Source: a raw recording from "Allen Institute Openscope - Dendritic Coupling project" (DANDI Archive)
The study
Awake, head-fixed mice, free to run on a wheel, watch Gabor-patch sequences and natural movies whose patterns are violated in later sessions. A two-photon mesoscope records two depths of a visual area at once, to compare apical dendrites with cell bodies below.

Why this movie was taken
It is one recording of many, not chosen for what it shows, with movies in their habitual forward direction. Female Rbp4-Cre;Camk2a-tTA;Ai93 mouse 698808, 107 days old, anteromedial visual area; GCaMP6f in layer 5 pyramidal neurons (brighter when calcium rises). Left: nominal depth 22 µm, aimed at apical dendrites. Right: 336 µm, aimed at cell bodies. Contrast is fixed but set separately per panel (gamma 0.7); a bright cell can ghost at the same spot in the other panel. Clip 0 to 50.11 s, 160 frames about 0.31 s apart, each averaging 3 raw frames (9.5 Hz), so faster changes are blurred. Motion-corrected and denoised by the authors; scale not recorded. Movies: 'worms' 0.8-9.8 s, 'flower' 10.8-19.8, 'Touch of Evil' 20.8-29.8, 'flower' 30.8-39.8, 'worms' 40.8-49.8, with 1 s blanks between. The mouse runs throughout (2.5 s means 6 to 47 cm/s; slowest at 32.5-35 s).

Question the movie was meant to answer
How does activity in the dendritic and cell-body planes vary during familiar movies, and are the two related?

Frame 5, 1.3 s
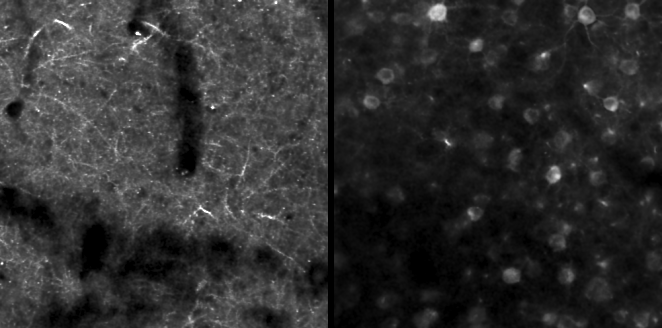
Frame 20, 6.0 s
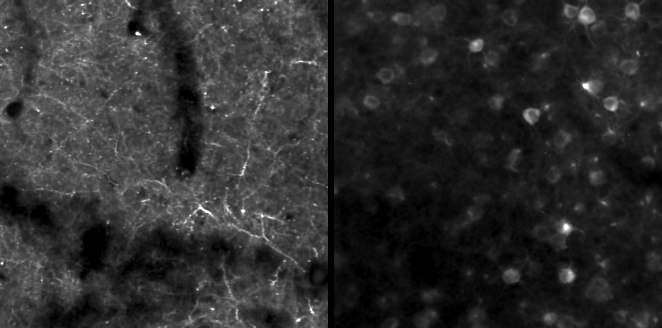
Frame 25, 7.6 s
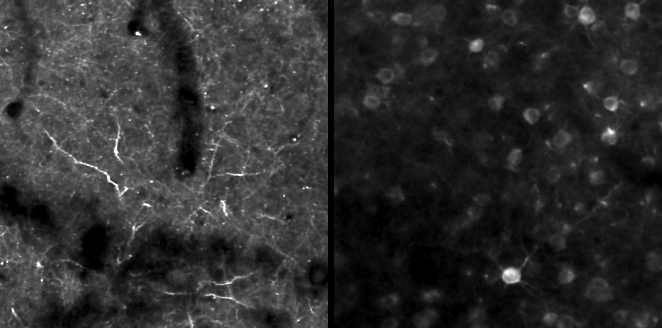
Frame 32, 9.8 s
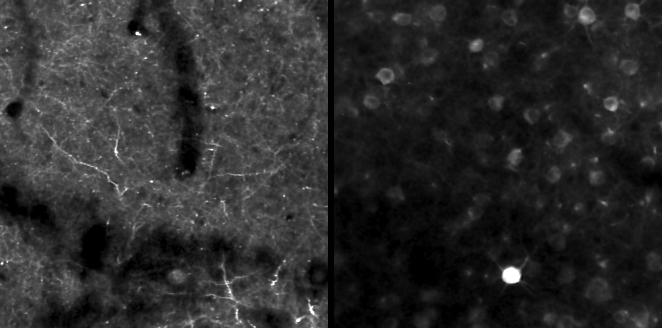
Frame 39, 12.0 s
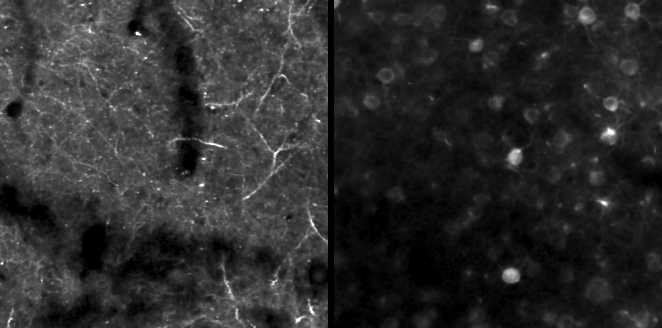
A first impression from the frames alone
A soma-branch pair active in both 'worms' showings and in no other movie, twice each time. Seen: in the sampled frames this soma is clearly bright at 1.3, 5.7-6.0, 42.9 and 47.0 s, with weaker signal at 7.6-8.5 s. It is close to invisible in every sampled frame from 12.0 to 40.0 s, through both 'flower' showings and 'Touch of Evil'. The noted joint events with the forked branch (1.6, 6.0, 42.5, 46.6 s) fall about 0.8 and 5.2 s into the first 'worms' and 1.7 and 5.8 s into the second, about 4 s apart each time. Inference: this is a better candidate for a movie-selective coupled neuron than the dominant cell, because two events recur with similar spacing. The summary found no whole-field 'worms' pattern, so selectivity could sit in a few cells. The 0.6-0.9 s shift argues against tight locking to single frames. A slow change in excitability that happened to bracket the middle of the clip would look the same.

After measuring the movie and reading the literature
One neuron fires only during one film clip
In a mouse's visual cortex, one deep-layer nerve cell fired clearly in all four forward showings of a clip called 'worms' on two days three weeks apart and in none of six showings of two other clips, but it was silent a week later when the mouse sat still and saw partly reversed versions.

This rests on one cell. Its soma fired in four of four forward 'worms' showings over two days and had no clear event in six showings of other movies, but none either in two partly reversed 'worms' showings on a third day. The tests that would settle it, every repeat in the session plus pupil and eye position, cannot be run on these excerpts.

The first reader saw two events per showing. There are three, peaking 0.78, 5.19 and 7.08 s after the first onset and 1.75, 6.17 and 7.43 s after the second. The forked branch follows at r 0.91 with no lag, as do six other tuft pieces (r 0.72-0.94), and neighbouring somata add little. The simplest reading is one layer 5 neuron whose visible tuft fires with its soma. The fork also shows two small blips outside 'worms'.

This clip alone is weak evidence for movie preference. Four of 70 active regions are 'worms'-only where shifts give two, and a slow change could bracket the middle.

The better test is the same field three weeks earlier, where this soma matches at r 0.97. The movies alternate there: flower, worms, flower, worms, Touch of Evil. Clear events fall only in 'worms', peaking 1.28, 1.14 and 5.24 s after onset; a bump in one 'flower' reaches 6% of the largest response. Two of 50 active regions are confined to both 'worms' showings that day. The first event came with the mouse still, by the caption. This argues against slow drift and against running as sole cause. Chance remains possible: label shuffling gives 1/100 at best, uncorrected, the other three 'worms'-only regions did not repeat, and across 22 matched regions preference is kept only as a trend (p 0.05-0.07).

Exact timing is not established (p 0.06-0.50). A week later the soma was in focus and silent; drift, violation and quiet state cannot be told apart. The tuft could not be followed to the earlier day. Denoising and three-frame averaging can blur timing but do not know which movie is on; the short excerpt is the larger risk. What drives the cell is untested.

Nearest in print is PMC8397750: sparse natural-movie episodes in V1, unstable in gain over weeks. Drift across layers (PMC8397766), movie fields in AM-PM (PMC10619982) and global soma-tuft events (PMC6974354) are also known. What is left is a single AM layer 5 example with its tuft imaged on one day; my searches found no report of one.

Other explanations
1. Slow excitability change bracketing the clip (the first reader's rival). For: order here is worms, three others, worms. Against: the 86-day order alternates and gives the same preference. About 7%.
2. Chance in a sparse cell from about 70 regions. For: 4 of 70 against 2.2 expected; 14/160 shifts at 86 d. Against: the cell was named from this clip before the 86-day file was opened; base rate there 2/50. About 15%.
3. Running or arousal as sole cause. For: silent at 114 d with the mouse still. Against: an event at 0 cm/s at 86 d; no event in 'flower' at 39-47 cm/s here (caption). Pupil and eye position unknown. Under 5% as sole cause; plausible as gain.
4. Optical bleed from a neighbour or the other plane. Against: compact soma, surround nearly flat, branches at other positions. Under 3%.
5. Processing: motion correction, the authors' denoising, averaging of 3 frames, fixed contrast. These can blur timing and hide faint signals; they have no access to movie identity, so are unlikely to make 'worms' selectivity. Choosing a 50 s excerpt could (see 2).
6. Branches from a synchronous second neuron. A neighbour at (561,243) correlates at r 0.71 with the soma but adds almost no weight. At 86 d the tuft plane matches only at 0.39-0.41, and the displaced fork position gives 89, -1 and 46 units at the three events. About 10%.
7. The silence at 114 d: drift, violation or quiet state cannot be separated.

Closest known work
Nearest: PMC8397750 (opened, passages). Mouse V1 L2/3 neurons give sparse episodes to a repeated natural movie, stable in time and unstable in gain over weeks. Same: sparse episodes in a tracked cell weeks apart, events weakening or missing. Differs: V1 L2/3, many repeats, precise timing. Left as new: an L5 AM cell, three clips compared, tuft imaged at the same time on one day.
PMC8397766 (opened, passages): natural-movie responses drift over weeks across layers, with gain and loss of single peaks. Same: would cover silence at 114 d. Differs: V1; no tuft imaging in the passages read.
PMC10619982 (opened, passages): 97% of LGN, V1 and AM-PM units are movie-tuned, 6.3 movie-fields on average in AM-PM, intact in immobile mice. Same: area, several fields. Differs: spiking units; no tracking over weeks in the passages read.
PMC6974354 (opened, passages): V1 L5 tuft signals are global and strongly coupled to the soma, unaffected by visual stimulation or running. Same: tuft pieces fire with the soma. Differs: V1, sparse labelling, gratings or darkness.
PMC10860604 (opened, passages): L5 somata and dendrites over days, V1, Gabor and flow violations, separate planes.
PMC10192216 (abstract only): dataset of pyramidal somata and apical dendrites over days.

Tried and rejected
Precise time-locking: correlation between showings 0.24 here (p 0.22), cross-session 0.14 (p 0.33), all four p 0.13; event-timing tests p 0.06-0.50. Excess of 'worms'-only regions: 4 against 2.2, p 0.16. Whole-field 'worms' pattern: repeat correlation 0.09 at zero lag, 0.11 at best (+0.3 s), highest of all pairs but small and not tested; no shared 0.6-0.9 s shift. Field-wide stability of preference over three weeks: trend only, p 0.05-0.07. Fork at 86 d: plane does not match. The dominant cell (511,275) as a lasting 'worms' cell: at 86 d that position has events in 'flower' only. Saturation in the soma, motion and repeated frames in this clip: none.

